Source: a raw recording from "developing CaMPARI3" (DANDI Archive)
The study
CaMPARI is a fluorescent calcium sensor that violet light converts permanently from green to red while calcium is high. It also dims reversibly when it binds calcium, the opposite sign to GCaMP. The authors compared CaMPARI1 and candidate variants in living mice by two-photon imaging.

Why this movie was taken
It is one of many recordings made to compare variants. Here CaMPARI1 variant 9 was delivered by retro-orbital injection of a PHP.N-capsid virus. Living mouse phpV9-4, visual cortex, about 100 µm deep by the recording's name, 950 nm excitation, during visual stimulation (type and timing not stored). Left: fluorescence; active neurons get darker. Right: same area, with the fall below each pixel's 85th percentile in this clip, in noise units (1 black, 17 white), so a calcium rise looks white. 150 frames, 0-59.6 s, 0.4 s apart, each averaging 12 raw frames; smoothed in time and space. Crop of 172x172 px from 512x512, enlarged 2-fold; scale unknown; may be rotated or mirrored. Crop and excerpt were chosen with the authors' traces, so not a random sample. Motion and bleaching are uncorrected; faint flickering mottle is noise, and tissue movement, bleaching, stray light or vessel shadows can also show on the right.

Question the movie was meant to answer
Does this variant's fluorescence change in visual cortex during visual stimulation, and if so where, when and for how long?

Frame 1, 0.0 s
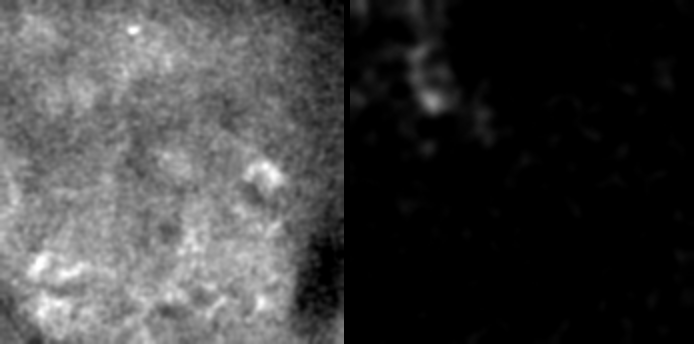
Neurons in superficial visual cortex, around the border of layers 1 and 2 if the 100 µm depth is right, fill this field with a dense felt of dendrites and axons, the neuropil. They carry CaMPARI1 variant 9, brought across the vessel wall by a neuron-favouring capsid. A few brighter bodies, one a partial ring around a dim centre, are probably somata with sensor-filled cytoplasm around a sensor-poor nucleus; the dark gap at the margin is probably a blood vessel, which holds no sensor and absorbs light.

When a neuron spikes or receives strong synaptic input, calcium enters through voltage-gated channels and NMDA receptors. Calcium then binds the sensor's calmodulin, the chromophore dims, and pumps and exchangers restore the resting level. The experiment asks whether visual drive produces such dimming.

Most of the tissue now sits near its bright, calcium-poor level, since the dimming map is almost empty, although bleaching over the clip would also favour an empty map at the start. One exception is a modest, elongated patch in the upper tissue. Its strongest end lies on the brighter lobe of a pale, blurred body that is probably another soma, and the rest crosses the neuropil above it. That cell and its neighbours may already have raised calcium, or the tissue may be slightly displaced or shaded at the start; the time course should help decide.

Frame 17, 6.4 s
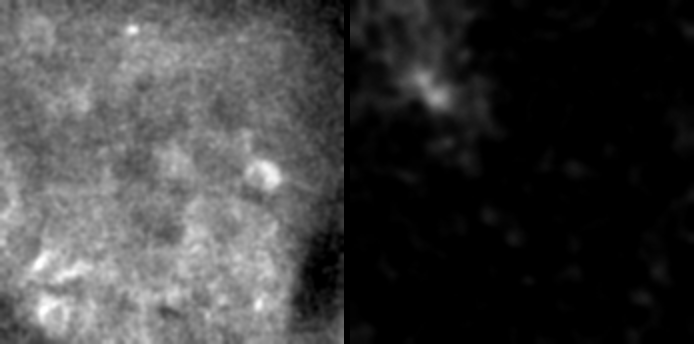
The pale upper soma and the neuropil above it stay dimmer than their own bright level throughout these six seconds, while the ring-shaped soma and the lower tissue show no clear dimming. The zone weakens somewhat around 3 s, then strengthens from about 5 to 6.4 s as a faint halo spreads around it. The neuropil between this cell and the tissue's upper edge also loses about 5% of its brightness between 4 and 6.4 s. It hardly shows on the map because it started unusually bright. So the upper tissue as a whole dims a little, more than one cell does alone.

If calcium is the cause, this cell and many small dendrites and axon terminals around it are probably active together, because the signal grades outward past the cell's outline. Repeated input could hold calcium up, and slow release of calcium by the sensor could stretch each response. The earlier idea of a brief displacement at the start now looks less likely. A slow tissue drift, or a vessel above shading this spot, remains possible. Without stimulus times, the change cannot be tied to vision.

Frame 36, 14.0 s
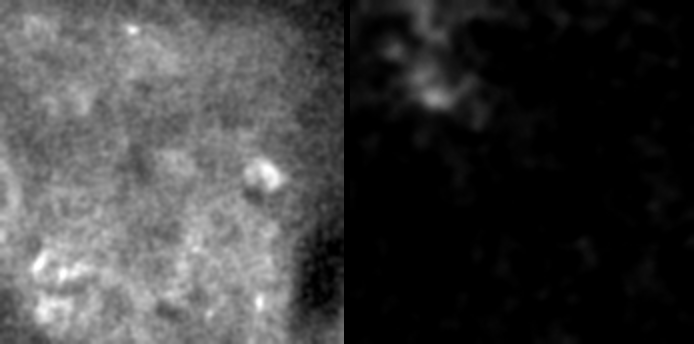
The pale upper soma and nearby neuropil remain below their bright level through 14 s, while the ring-shaped soma and the surrounding tissue show no sustained dimming. The strengthening noted at 6.4 s peaks by about 7 s and does not grow into a larger response: the core is weaker by 8.8 s, weakest at about 10 s, and partly back from 11.6 s. These swings are only a few percent of the brightness, and the halo changes shape from one time point to the next, so I would not count them as separate calcium events.

A single burst of spikes would normally be cleared within a few seconds, so calcium could explain this only if input kept arriving or this sensor releases calcium very slowly. Bleaching predicts the reverse, with tissue brightest early. Because the reference comes from this clip, the zone must be brighter at some later time. That recovery could mean calcium falling, but also a slow focal shift or an overlying vessel narrowing and shading less; its speed and outline should help separate them.

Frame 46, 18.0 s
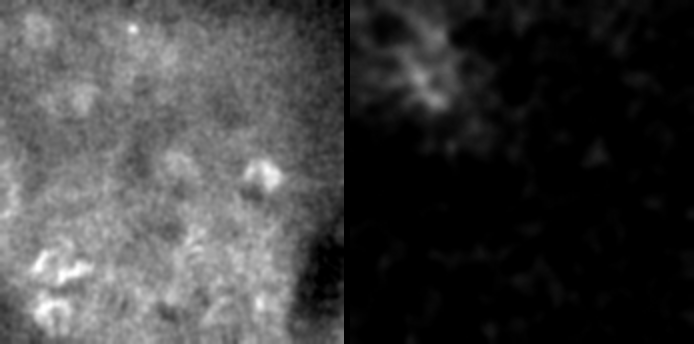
The dimmed zone now covers more of the upper neuropil without becoming more intense. Its core on the pale upper soma weakens until about 16 s and then partly returns, while the weak dimming around it spreads and stays spread through 18 s. This is better supported than the brief halo at 6.4 s because it lasts several time points. If calcium is the cause, more dendrites and axon terminals around that cell are probably receiving modest input, rather than the same few being driven harder.

Small gaps inside the spread stay undimmed, most clearly a rounded one beside the core at 16.8-17.2 s. It could be a cell body at rest among active processes, but it fades by 18 s, so it may be only noise. The ring-shaped soma still shows no clear dimming.

The pale soma keeps the same sharpness as the zone spreads and the tissue does not slide sideways, so movement is not visibly responsible. Slow shading from above remains a real alternative. The gradual growth, with no sharp onset, does not point to one synchronous visual response.

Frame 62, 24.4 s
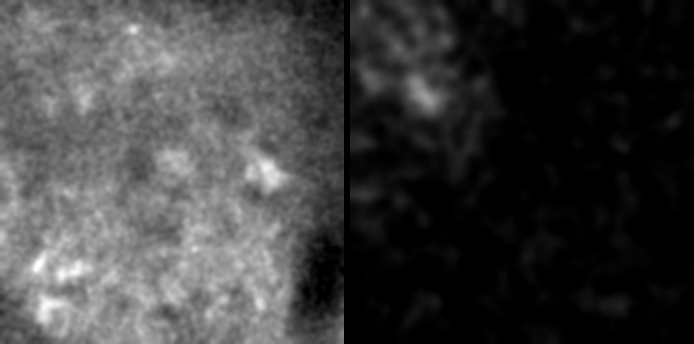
The dimmed zone persists, with no clear new response. Its core stays almost in place over the pale upper soma through 24.4 s, and the dimming around it becomes slightly deeper and wider, the upper corner of the tissue losing another 2-3%. That surround keeps rearranging: it fills in above the core at 22.4-23.2 s, then breaks into patches. If calcium is responsible, the stable core would mean sustained input to that cell and its neighbouring processes, or very slow calcium release by the sensor. The shifting surround is too inconsistent to read as activity spreading between processes.

The ring-shaped soma shows no dimming. Its outline varies from one time point to the next by no more than noise would produce, so it gives no sign that the optical section has moved. The rounded gap beside the core has not lasted, so it was probably noise rather than a resting cell.

At 24.4 s the neuropil at the margin opposite the ring-shaped soma also starts to darken, by about 4%. It lies well away from the core, so it may be a second source or the edge of a larger change outside the field.

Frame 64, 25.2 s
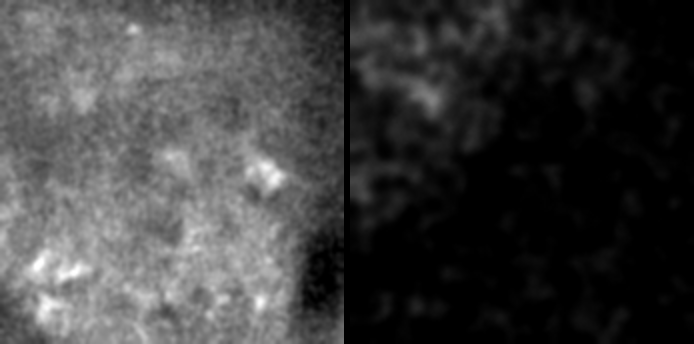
The neuropil now dims over a wider area while its long-lasting core changes little. The margin opposite the compact soma leads, about 6% darker by 25.2 s. Between 24.8 and 25.2 s the upper neuropil joins it, losing 3-5% of its brightness well beyond the original zone, while the core over the pale upper soma is only slightly weaker on the map. The lower tissue and the compact bright soma stay near their bright level.

If calcium is the cause, many dendrites and axon terminals begin to receive weak input at nearly the same time, perhaps from axons that branch widely through superficial cortex, while the pale soma is not driven further. The change is small and has no sharp edge, but averaged over each region it clearly exceeds the earlier fluctuations.

The cells hold their places, so sideways tissue movement does not explain it. A vessel above that begins to shade the tissue would also dim a broad area smoothly. Neural input becomes more likely if single cells or processes stand out as the dimming deepens.

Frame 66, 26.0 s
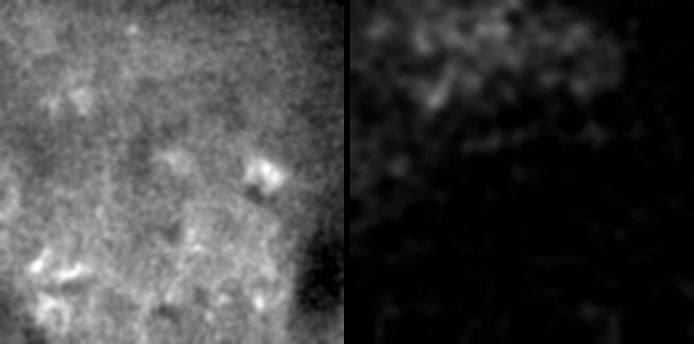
The dimming in the upper neuropil deepens to about 6-8% by 25.6 s and holds there at 26.0 s, extending farther toward the compact soma's side, so it is no longer a single-frame fluctuation. That fits many dendrites and axon terminals receiving weak shared input, with too little calcium in any one of them to stand out.

Two other places do the opposite. The pale upper soma and the tissue just below it are slightly brighter, by 1-2%, and the margin opposite the compact soma has stopped darkening and begins to return. If these are calcium signals, different groups of processes are rising and falling out of step rather than in one field-wide response. On the map the old core also turns from a patch into a narrow streak, but at this signal level its outline is too noisy to show a particular dendrite.

The somata keep their positions, so a sideways shift is not the cause; uneven shading by a vessel above could still be. The compact bright soma still shows no dimming. A weak, regional neuropil response remains possible.

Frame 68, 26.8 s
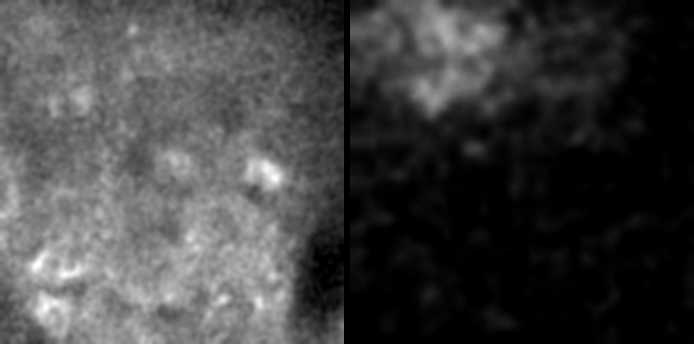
The upper neuropil now dims clearly, its strongest fall so far, around and above the old core. After a pause near 26 s it builds slightly by 26.4 s and faster by 26.8 s, when its darkest part is about 10% below its level before 24 s. The weaker dimming on the side toward the bright soma does not strengthen. If calcium is the cause, many neighbouring dendrites and axon terminals are probably receiving shared input together in this second step, with calcium entering faster than pumps remove it. The signal's patchy, graded texture suits mixed processes better than one cell, and the pale soma at the old core also starts to darken.

The compact bright soma keeps its position and stays undimmed, and the lower tissue remains near its bright level, which argues against bleaching or a field-wide loss of light. The other somata also keep their places, so tissue movement is not needed to explain the change. A widening vessel above could still shade this region: in other mice, visual gratings lower even calcium-insensitive GFP fluorescence in visual cortex, probably as blood blocks light (PMC12119086). The time course alone cannot show that vision triggered it.

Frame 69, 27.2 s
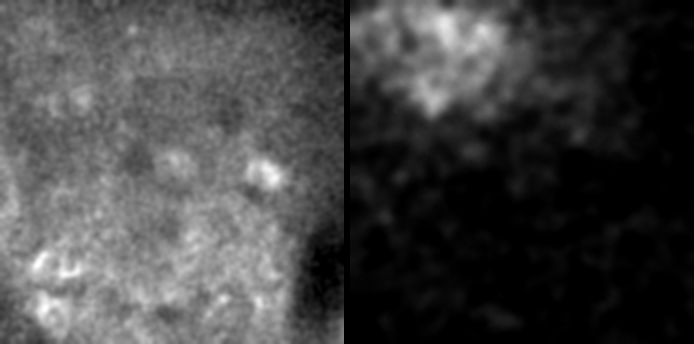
The upper neuropil is still dimming. By 27.2 s the fall is deeper and fills more of the same patch, strongest toward the tissue's upper edge, and the raw fluorescence there is slightly darker too. If calcium is the cause, entry into many neighbouring dendrites and axon terminals still outpaces removal, so their input probably continues or the sensor's response lags it. Smoothing in time hides the true onset speed.

The patch deepens in place: its pointed lower end and a small weakly dimmed gap inside it keep their positions. The compact soma and the paired bright cells below also largely hold their shapes, so tissue movement now explains this step less well. The weak dimming toward the compact soma fades slightly, which suggests a local response rather than one spreading across the field.

That soma remains undimmed, so this cell shows no sign of joining in. A vessel widening above the patch could still shade it smoothly, and no stimulus time links the rise to vision.

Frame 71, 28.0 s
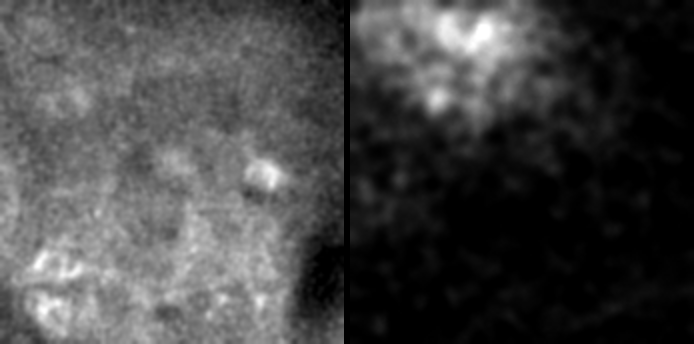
The upper neuropil is still dimming, and its dimming becomes uneven. Its strongest part deepens to about 17% below the earlier level by 28.0 s, and the flank and skirt toward the compact soma deepen too, by 8-9%. The tissue between the strongest part and the pale upper soma only levels off, at about 8%, which leaves the former pointed lower end looking like a small, separate spot. The weak dimming farthest toward the compact soma's side has already started to lift. If calcium is the cause, some dendrites and axon terminals are probably still receiving growing input while others have reached a balance of entry and removal.

The small spot lies on the brighter lobe of the pale, blurred body that is probably a soma, the same place as the early core. This cell or a process beside it may be taking in calcium, since it is about 5% darker than before.

Even a bright punctum inside the patch has faded with its surroundings. Shared calcium entry could do that if it is a sensor-filled process, but so could shading by a vessel above. The compact soma remains undimmed and the cells stay in place.

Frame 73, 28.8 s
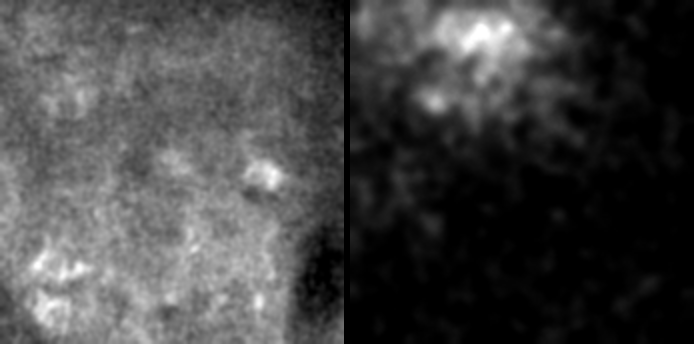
The upper neuropil reaches its strongest dimming at about 28.4 s and then begins to recover, unevenly. The strongest part holds near 17-18% below its earlier level through 28.8 s, while the flank away from the compact bright soma and the small spot on the pale soma already brighten. If calcium is the cause, pumps and exchangers now outpace entry in those dendrites and axon terminals, while processes in the strongest part still receive input or carry sensor that has not yet released its calcium.

The strong part also reaches slightly farther toward the compact soma's side, where the flank is still darkening to about 10%, with faint patches below it. This could be activity passing to neighbouring processes. The small spot and the faint tail beside it keep their places, so a sideways shift of the tissue does not explain it. A patch of shade that moves across still tissue, for instance from a vessel changing shape above, could.

The small spot fades without moving, a modest point for a local signal in that cell or process. The compact soma remains undimmed.

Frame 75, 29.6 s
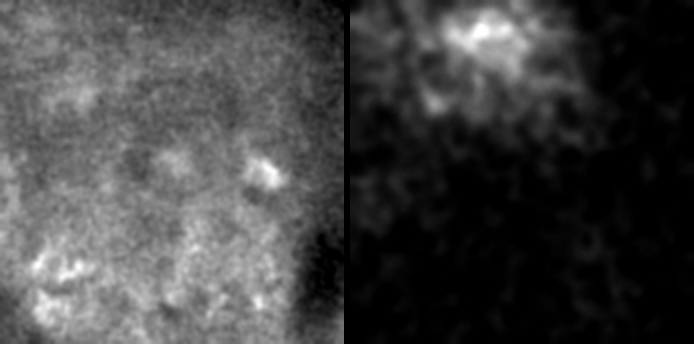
The upper neuropil recovers slowly and unevenly. Its strongest part weakens only a little through 29.6 s, while the side away from the compact soma recovers quickly and the small spot on the pale soma is back near its level before the event. If calcium is the cause, pumps and exchangers are gaining on entry, but the most strongly affected dendrites and axon terminals still receive input or their sensor is releasing calcium slowly.

Against that trend, the flank of the strong part on the compact soma's side is still darkening at 29.6 s, and the skirt below it holds at about 8%. Neighbouring processes there may be recruited later, so recovery is starting on one side while dimming continues on the other. The compact soma itself remains undimmed.

The pale body looks brighter on the side of the spot as the spot fades, as local calcium recovery would predict, and the cells show no lasting change of outline that would point to refocusing. Shade from a vessel above that relaxes or shifts could also give this uneven decline.

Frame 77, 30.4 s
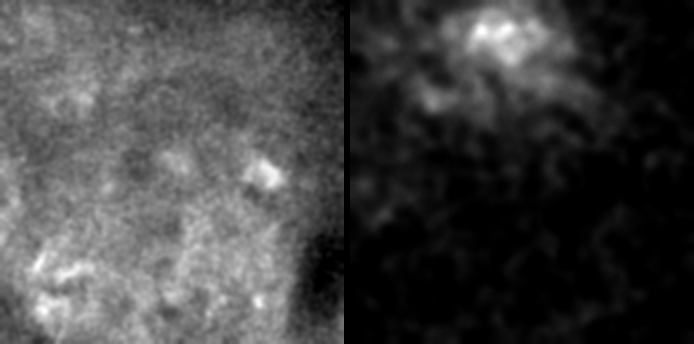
The upper neuropil is still recovering, but its remaining dimming is shifting toward the compact soma rather than fading evenly. The flank away from the compact soma is within about 2% of its earlier level by 30.4 s, while the flank on the soma's side reaches its own maximum, about 12% below its earlier level and two seconds after the strongest part peaked. If calcium is the cause, some dendrites and axon terminals are clearing it while neighbours still receive input or were recruited later. Their sensor may also release calcium at different rates.

The small spot softens and spreads without moving much and the cells stay in place, so a rigid sideways shift of the tissue does not explain the change in the strong part. A slowly moving patch of shade from above could. Faint mottle across the lower tissue fits noise better than new activity.

The compact soma remains undimmed. Several seconds of slow, uneven decline show no sharp end to a shared input.

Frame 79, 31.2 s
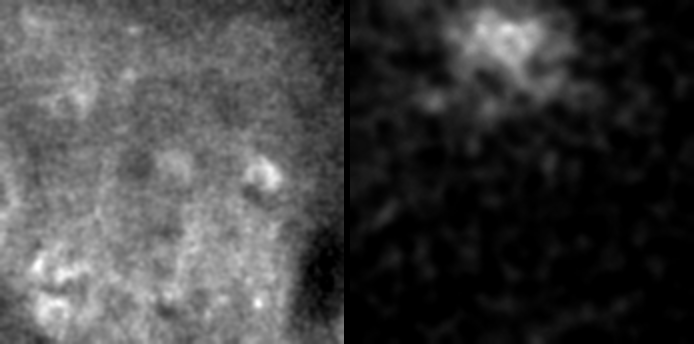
The upper neuropil recovers more clearly now, and its strongest dimming lies farther toward the compact soma's side than at 28 s. The strongest part changes little at 30.8 s, then weakens by 31.2 s, and the flank on the soma's side begins to follow. The skirt below looks broken on the map but keeps an average dimming of about 7%. If calcium is the cause, removal now exceeds entry even in the most affected dendrites and axon terminals, while processes toward the compact soma still receive input or their sensor releases calcium later.

Away from that side, the pale upper soma and the neuropil just below it have recovered past their level of 16-24 s and are about 2-4% brighter than it. That is what would follow if the long dimming seen from the start of the clip were ending too, by calcium falling there or by shade lifting.

The compact soma and the paired lower cells show no somatic dimming and no lasting change of outline. A source that moves over still tissue, neural or vascular, fits better than tissue displacement.

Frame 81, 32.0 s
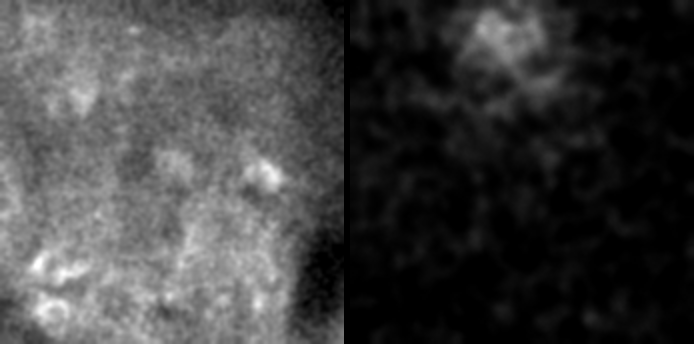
The upper neuropil keeps recovering, now at a steadier pace. Its strongest part weakens at both 31.6 and 32.0 s, and the flank on the compact soma's side now recovers quickly as well. If calcium is the cause, pumps and exchangers are clearing it from most of these dendrites and axon terminals, or the sensor is still releasing what it bound. The skirt toward the compact soma's side fades least, leaving an oblique strand that joins it to the core. Processes there may recover later, but one continuous dendrite cannot be inferred from such a smoothed map.

The small spot dissolves into a faint band. The brighter lobe of the pale soma is now 5-6% above its level of 16-24 s, and the neuropil around it is also brighter than before. This is an overshoot past the earlier state, not just a return, as expected if the earlier sustained dimming is lifting as well.

The compact soma shows no dimming and the cells hold their outlines, so a changed focus is not needed. A vessel above slowly relaxing or shifting still fits.

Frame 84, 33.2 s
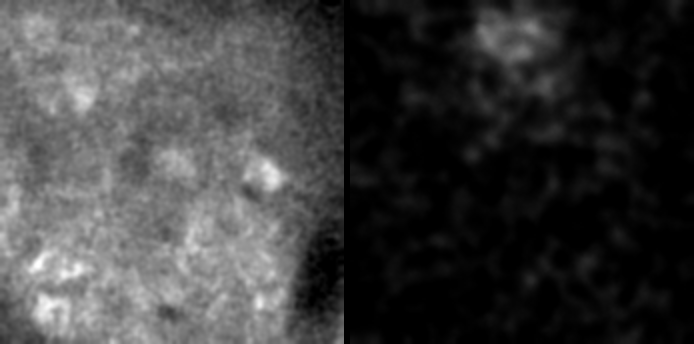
The upper neuropil keeps recovering, and what remains of its dimming lies mainly toward the compact soma's side. The former strongest part weakens to about 7% through 33.2 s while the flank beyond it, toward the soma, stays at about 8%. If calcium is the cause, removal exceeds entry almost everywhere, with the last dimming where it peaked latest. The main rise took about three seconds, in two steps, but the decline has already lasted about five. Slow calcium release could explain part of that asymmetry: purified CaMPARI1 lets go with a half-time near 2.4 s (PMC6202339), although variant 9 may differ. Fading input or a slowly relaxing vessel above would do the same.

The oblique strand loses its clear continuity by 32.8 s, so it was probably overlapping patches rather than one process. Two faint spots farther down are close to the mottle and do not establish new activity.

The pale upper soma continues to brighten, its brighter lobe now about 9% above its level of 16-24 s. The compact soma keeps its shape and stays undimmed.

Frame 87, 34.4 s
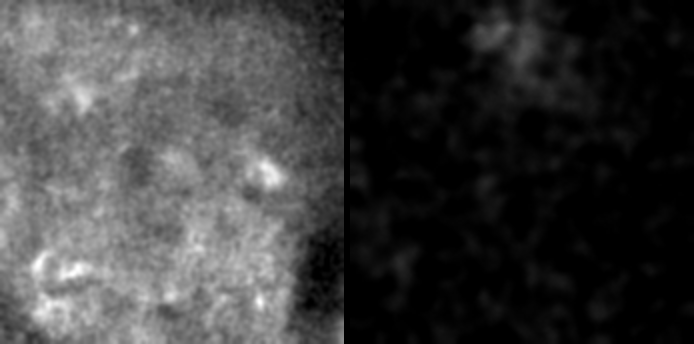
The upper neuropil is well into its recovery, with about a quarter of the peak dimming left. The remaining dimming weakens by 33.6 s and further by 34.0 s, then changes little, leaving a compact remnant beside a short, faint streak, both displaced toward the compact soma's side. If calcium is the cause, most of these dendrites and axon terminals have cleared it, while a few still receive weak input or hold sensor that has not released its calcium. About six seconds after the peak, this tail is longer than the rise.

The two remnants might be separate groups of processes recovering at different rates, but they lie close to the noise and their split rests on two neighbouring time points, so I would not rely on it.

The pale upper soma is about 10% brighter than at 16-24 s and the neuropil around it about 5% brighter. If calcium is the cause, that cell is now closer to rest than it was before the event.

The faint spots farther down fade in place or give way to others, as noise would. The compact soma shows no dimming. A vessel above slowly relaxing or shifting remains possible.

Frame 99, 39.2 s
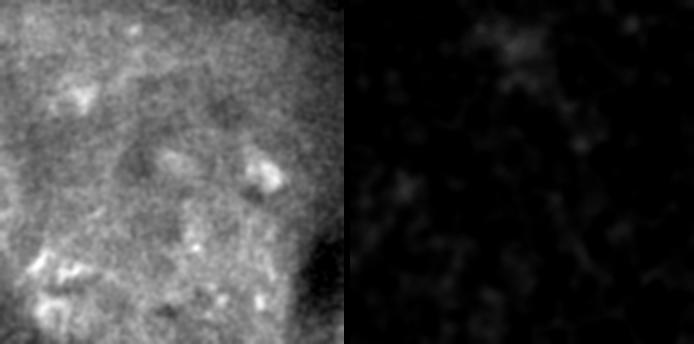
The upper neuropil settles into a weak, slowly shrinking remnant instead of responding again. The dimming fills in slightly at about 36 s and reaches a little farther toward the compact soma, but this extension breaks up over the next two seconds and the core is fainter by 38.4-39.2 s. If calcium is the cause, most of these dendrites and axon terminals are near rest, with weak continuing input or slow sensor release keeping the remnant about 2-4% dimmed more than ten seconds after the peak. The brief filling-in is too small to count as new activity.

The two remnants at 34.4 s merge and rearrange, so they were probably not separate groups of processes.

The lasting change is in the pale upper soma, which brightens to about 12% above its level of 16-24 s, with the neuropil around it about 5% above. It has held or gained brightness for several seconds, so this is more than a noise fluctuation: its earlier dimming has ended, through falling calcium, lifted shade or a local change of focus.

A faint spot beside the compact soma stays in place from 37.6 s, but it barely exceeds the mottle. The soma itself remains undimmed. A tail this long also keeps a slow vascular contribution plausible.

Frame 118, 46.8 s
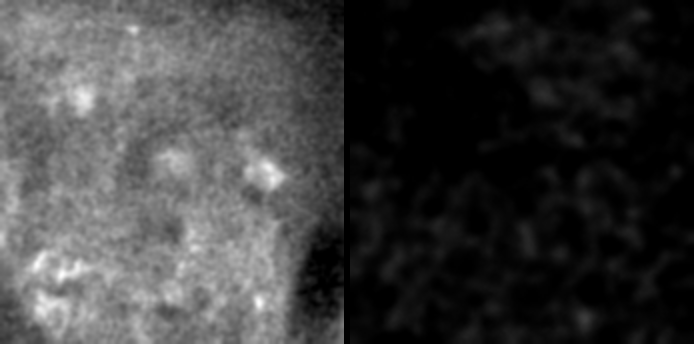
The upper neuropil has nearly finished recovering and does not respond again. Its core thins to a faint branching trace by 40.4 s and has lost its fixed centre by 41.6 s. If calcium is the cause, most of these dendrites and axon terminals are now close to rest, with any remaining entry or slow sensor release too weak to separate from noise. The pale upper soma keeps its new, brighter level.

A broader faint patch appears at 42.4-43.2 s, but it breaks into ring-like pieces by 44.4 s and keeps rearranging through 46.8 s. It never approaches the earlier response, so I would not call it a second event. The spot toward the compact soma wanders and is gone by 43.2 s, so it was probably noise.

Weak mottle becomes more widespread in the lower tissue by 45.6-46.8 s, as that tissue loses a little over 1% of its brightness. Slow bleaching would explain this better than scattered neural activity. The compact soma remains undimmed.

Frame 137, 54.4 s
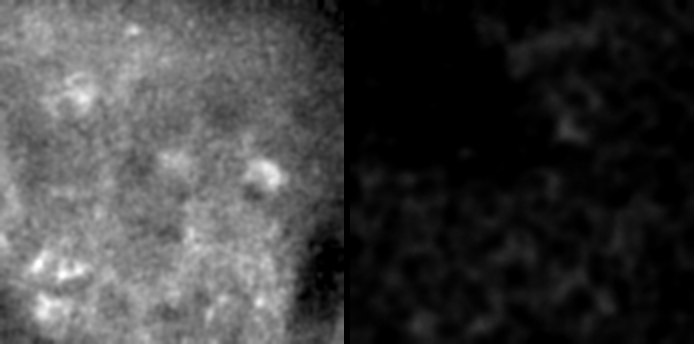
The neuropil stays near rest, with no new response from 46.8 to 54.4 s. In the upper tissue that responded earlier, faint dimming comes and goes in changing pieces. At 54.4 s it forms a short band and a separate spot, but both are far weaker than the earlier response and rest on one time point. Scattered low-level input could do this, though so could noise.

The lower tissue and the upper tissue toward the compact soma keep a weak mottle whose details reshuffle, while the pale upper soma and the neuropil around it are empty on the map. Slow bleaching accounts for this difference: most of the tissue has slipped a percent or two below its earlier bright level, but the region around the pale soma has only now reached its own brightest level, so nothing there can register as a fall.

That soma keeps its brighter level without a matching dimming signal, so the state it entered after the event is stable. If the earlier response was neural, visual stimulation has not visibly evoked a comparable repeat here, though the stimulus times remain unknown.

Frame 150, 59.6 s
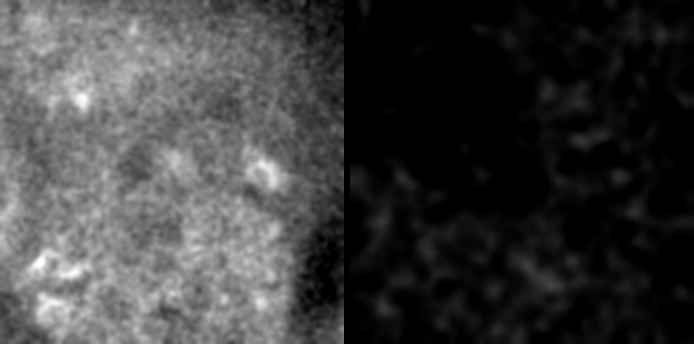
The neuropil stays near rest to the end of the clip, with no second response. The short band and spot in the upper tissue at 54.4 s fade within about two seconds, and the weak pieces that follow keep changing place. A faint patch in the lower neuropil is slightly stronger at 58.8-59.6 s. It is far below the earlier response, so it could be weak input, noise or slow bleaching.

The compact soma never dims beyond the couple of percent that the lower tissue also loses, and it has only a faint spot on the map now. The pale upper soma stays at its bright level.

Over the minute, the clearest change is one regional dimming in the upper neuropil, rising from about 25 to 28 s and fading over more than ten. It recovered first around the pale soma and last toward the compact soma, and it left the pale soma about 12% brighter than before. Shared synaptic input is plausible, but a vessel above or another moving shade remains possible, and without stimulus times the clip cannot show that vision caused it.

